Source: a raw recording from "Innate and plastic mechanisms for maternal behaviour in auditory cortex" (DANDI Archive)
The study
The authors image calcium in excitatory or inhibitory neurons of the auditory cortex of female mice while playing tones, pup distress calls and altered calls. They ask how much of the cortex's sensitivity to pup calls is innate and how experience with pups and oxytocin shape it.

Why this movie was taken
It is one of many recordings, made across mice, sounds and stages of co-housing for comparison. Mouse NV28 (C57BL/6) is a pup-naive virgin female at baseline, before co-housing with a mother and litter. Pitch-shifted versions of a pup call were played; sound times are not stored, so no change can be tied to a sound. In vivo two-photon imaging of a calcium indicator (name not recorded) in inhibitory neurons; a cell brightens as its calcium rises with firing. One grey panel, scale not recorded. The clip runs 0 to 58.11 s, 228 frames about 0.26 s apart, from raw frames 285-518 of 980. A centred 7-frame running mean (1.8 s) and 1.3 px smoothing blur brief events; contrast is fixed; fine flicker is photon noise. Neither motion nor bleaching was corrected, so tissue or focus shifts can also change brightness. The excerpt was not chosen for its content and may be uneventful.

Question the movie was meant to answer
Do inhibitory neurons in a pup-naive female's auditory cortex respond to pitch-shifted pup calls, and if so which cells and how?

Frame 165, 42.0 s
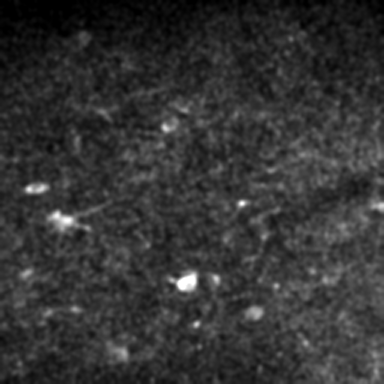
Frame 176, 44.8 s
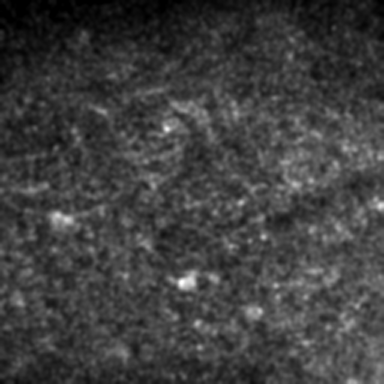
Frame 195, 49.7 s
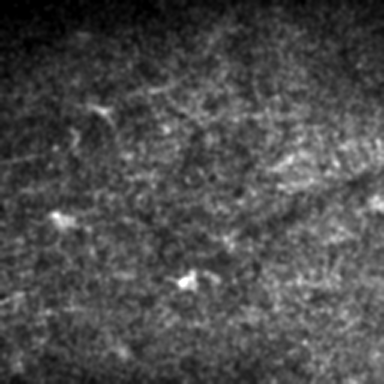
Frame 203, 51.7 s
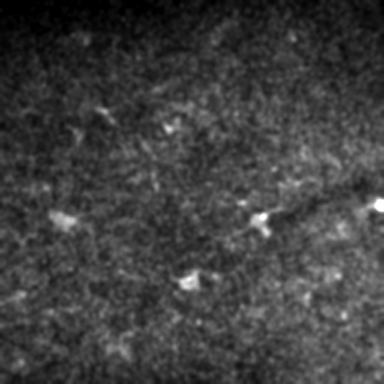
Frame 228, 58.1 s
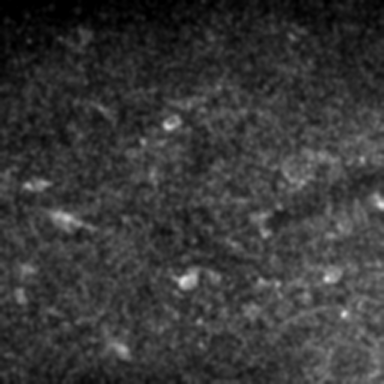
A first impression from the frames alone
One interneuron shows a large double-peaked event in which its soma overtakes its descending process. Frames: a dim outline of this cell is present near 11-16, 23-29 and 34-36 s, usually with the descending process or its tip as bright as the soma or brighter. From 50.4 s the cell is about 2.3 times brighter. It dips near 52.5 s, rises again to 53.5-54.0 s and is faint by 56.1 s. By 54.8 s the soma clearly outshines the process, the reverse of its usual pattern. At 54.0 s the field most resembles that of 13-15 s, yet the cell has about twice the contrast. Inference: this looks like real firing, probably in two bouts, with calcium differing between soma and process. It is absent at the other surges, so it could be pitch-selective or unreliable.

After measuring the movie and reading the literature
One inhibitory cell fires in several quick bursts
One inhibitory neuron in a mouse's hearing cortex gave an abrupt calcium flash and, about two seconds later, a few smaller ones, which the movie's frame-averaging stretched into two similar humps; whether its cell body really outshone its branch depends on where one measures.

The tests this finding most needs cannot be run here: no z-stack, no unaveraged frames, no sound times. What follows concerns one cell and one run of events in one movie.

An inhibitory neuron beside a dark, vessel-like band brightens strongly late in the clip, from window means of 50-170 units above background (225 at most) to 394 and 379, with a dip to 213 between. That is real. Each displayed frame averages seven raw frames, so seven times the change between neighbouring frames gives the difference of two raw frames. Read this way, the first hump is one transient: +1306 in a single raw frame at 50.9 s, noise 100, with a mirror-image fall seven frames later. Its decay is 0.35 s or less; slower values fit worse. The second hump is at least three smaller onsets between 53.5 and 55.0 s. Averaging therefore made the plateaus, the equal heights and the dip. Another cell shows the same seven-frame signature, and a movie averaged over five frames shows a five-frame one.

Motion is unlikely to cause the onset: soma and process light together, at z 18.8 against 6.1 at most elsewhere. It is less well excluded for the second hump. There, other places change as much or nearly so, the image has shifted by up to 1.6 px, and the cell's earlier brightest period, 13-16 s, came at a similar shift.

The reported soma-process reversal is only partly supported. One ROI choice shows it clearly, but across 144 overlapping choices the order flips in 56 for the first hump and 63 for the second. The sturdy part is that the soma gains more than the process in the second hump, in 144 of 144 choices. Yet at onset the process jumps as much as the soma (1390 vs 1306), and only 2 of 12 large steps differ between them, both resting on the same raw frames. My first explanation, equal jumps from unequal resting levels, fails arithmetically. Faster decay in the thin process would work but is not established. ROI geometry, focus and compartment differences all remain open.

The cell had a smaller transient at 14.4 s. The same field in a later session shows no identifiable counterpart. Pitch selectivity cannot be judged.

The nearest opened papers describe calcium in interneuron dendrites in awake mice (PMC6428725; PMC9640570) and slower somatic kinetics in excitatory cells (PMC6974354). The source paper could not be opened. This is ordinary interneuron activity; the useful lesson is not to read event shape from averaged movies.

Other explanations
1. Focus or tissue shift produces the onset: about 0.05. Against: onset confined to the cell, z 18.8 vs 6.1 elsewhere. For: a field-wide surge is just ending and there is no z-stack.
2. Focus or position shapes hump 2 and the soma/process ratio: about 0.35 as a contributor. For: registration shift reaches 1.6 px in hump 2, similar to 13-16 s, when the cell was at its earlier brightest; hump-2 steps are not unique in the field. Against: best-matching frames 53-58 have soma 158-224 vs 328-358, though structural correlation is only 0.23-0.31.
3. Averaging, smoothing and display: cause of hump shape about 0.9, of the event itself below 0.05.
4. ROI placement and shape of a thin bright process spot: about 0.4 as main reason for the apparent reversal (56-65 of 144 choices flip).
5. Dendrite- or soma-specific calcium: about 0.1. For: 2 of 12 steps. Against: 10 of 12, and those 2 share raw frames.
6. Pitch-selective or unreliable response: cannot tell.

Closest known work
Nearest opened: PMC6428725 (passages), in vivo calcium in interneuron dendrites of hippocampus in awake mice; its introduction says spike-evoked calcium declines with distance from the soma in most interneurons. Same: interneuron compartments in vivo. Differs: hippocampus, locomotion, traced cells.
PMC9640570 (opened, passages): hippocampal parvalbumin interneurons, awake; global events shrinking with distance from the soma, and local dendritic spikes. Differs: area, fast 3D imaging with field potentials.
PMC6974354 (opened, passages): soma and dendrites of visual cortex layer 5 cells; highly correlated events, slower rise and decay in the soma. Differs: excitatory cells, GCaMP6s, many events.
PMC8387235 (opened, passages): same laboratory; photometry and single units, no compartment imaging in the passages read.
PMC7459331 (not opened, abstract only): sparse bursts in trained mouse auditory cortex.
Left as new: nothing established beyond one more example, in one auditory cortex interneuron.

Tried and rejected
Equal jumps from different resting levels as cause of the reversal: rejected by arithmetic. Ridge prediction of soma from field state: cross-validated R2 -2.16, not used. Several control ROIs in a check were misplaced by the sheet header; replaced in a check. First saturation count used the wrong box; redone in a check. First registration crashed. rec_15980807 as same field: no (0.11). Soma/process ratio as a general rule: rises in main cellL (3.13 to 3.95) and two pairs of cell B in rec_15980807, falls in cell A (3.21 to 2.95); pairs with near-zero process signal not usable. The cell's onset is not the largest step in the movie: another cell reaches z 18.9 downward, and steps of z 13-16 are common.

